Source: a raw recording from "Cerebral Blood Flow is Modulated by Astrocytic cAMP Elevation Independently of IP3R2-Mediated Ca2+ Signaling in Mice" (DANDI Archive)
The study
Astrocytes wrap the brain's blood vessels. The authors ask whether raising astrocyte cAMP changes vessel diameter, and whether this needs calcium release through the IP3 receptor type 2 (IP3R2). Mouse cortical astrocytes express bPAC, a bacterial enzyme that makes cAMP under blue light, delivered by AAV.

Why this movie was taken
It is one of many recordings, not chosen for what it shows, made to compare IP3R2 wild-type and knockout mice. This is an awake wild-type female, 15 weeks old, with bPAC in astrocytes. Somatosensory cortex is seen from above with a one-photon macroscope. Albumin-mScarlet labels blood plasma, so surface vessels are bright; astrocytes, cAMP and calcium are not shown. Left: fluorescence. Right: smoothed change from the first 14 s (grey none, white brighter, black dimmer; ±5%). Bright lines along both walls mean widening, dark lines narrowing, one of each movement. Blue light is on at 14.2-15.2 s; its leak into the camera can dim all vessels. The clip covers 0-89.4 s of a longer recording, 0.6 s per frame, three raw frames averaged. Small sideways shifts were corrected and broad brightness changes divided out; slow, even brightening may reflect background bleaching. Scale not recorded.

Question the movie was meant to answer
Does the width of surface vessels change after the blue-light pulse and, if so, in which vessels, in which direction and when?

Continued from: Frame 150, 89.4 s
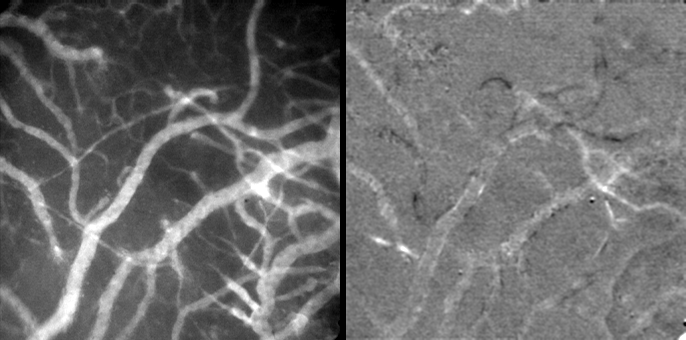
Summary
Smooth muscle sets the calibre of pial arteries, while pressure, arousal and movement also affect it. Astrocyte endfeet lie beneath these vessels and around penetrating arterioles; bPAC tests whether their cAMP can change that tone. The presumed arterial tree was never still. Before light it was wide at 0 s, near baseline at 1.2 s, wide at 3.0 s, narrow at 4.2-5.4, 9.0 and 12.0 s, and wide again at 13.2 s, one second before the pulse at 14.2-15.2 s. Afterwards it kept swinging: dilations at 19.2, 23.4, 28.2, 36.6, 43.2, 48.0, 57.6, 67.8, 71.4, 75.0 and 87.6 s alternated with narrowings, notably at 22.2, 30-31, 38.4, 40.2, 44.4, 49.8, 55.2 and 73.2 s. The largest dilation came at 87.6 s, about 18% in the left arm and 14% in the trunk, against at most 9% and 6% before light. By 89.4 s the arms were slightly below baseline and the trunk nearly back. The presumed vein changed width by no more than about 3%, as a slow drift, although its lumen brightness changed. Because the vein did not follow the swings, smooth muscle tone, not movement or focus, is the likely driver.

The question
This movie answers partly. Surface vessel width does change after light, in the presumed arteries and in both directions, but it did so before light as well. I see no light-locked or sustained response: mean tree width was within about 1.5% of baseline in each quarter-minute from the pulse to 72 s, and the swings had about the same spread before light (2.6%) and from 15.6 to 85 s (2.8%). Only the 87.6 s dilation clearly exceeds the baseline range. It lasted about three seconds, so it is more easily explained by movement or arousal, though behaviour is not shown and the 14 s baseline is short. Leaked light obscures the pulse itself. Arteries in recordings from other animals also swing before light, and in one IP3R2 knockout they widened for about two seconds right at the pulse, so single trials vary. One wild-type recording cannot exclude a small effect or test IP3R2; repeated trials, no-bPAC controls and knockouts are needed.

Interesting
1. Arterial segments do not always change together: the arms narrowed before the trunk at 30.0, 49.2 and 68.4 s, and the left arm and right branch parted at 39.0 s. Averaged over the clip the trunk and stem follow the left arm by only about 0.1 s, less than a frame. In awake mice, stimulus-evoked dilation spreads from arterioles back to the upstream pial arteries [PMC7481125]; a similar order may act here on top of a shared drive. Moderate confidence for the single events, low for the delay; measure diameters by fast line scans while tracking locomotion, pupil and focus.

2. Thin vessels at the presumed venous confluence brighten as arteries narrow, as at 22.2 and 89.4 s, a clear negative correlation that was present before the light too. Red cell content or flow may change downstream, but focus or brightness correction could mimic this. Good confidence in the pattern, low for the cause; label red cells and measure their speed, with a second plasma-independent reference.

3. A small curved vessel dims gradually from about 9 s, before the light, until about 43 s and stays dim, largely regardless of arterial width, while a short segment beside the stem brightens slowly from about 10 to 50 s and stays bright. Because both drifts begin before the pulse, cAMP need not cause them. Red cells may have been rerouted or stalled. Moderate confidence that the signal changed, low for the cause; two-photon imaging of red cell flux, with and without light, would test it.

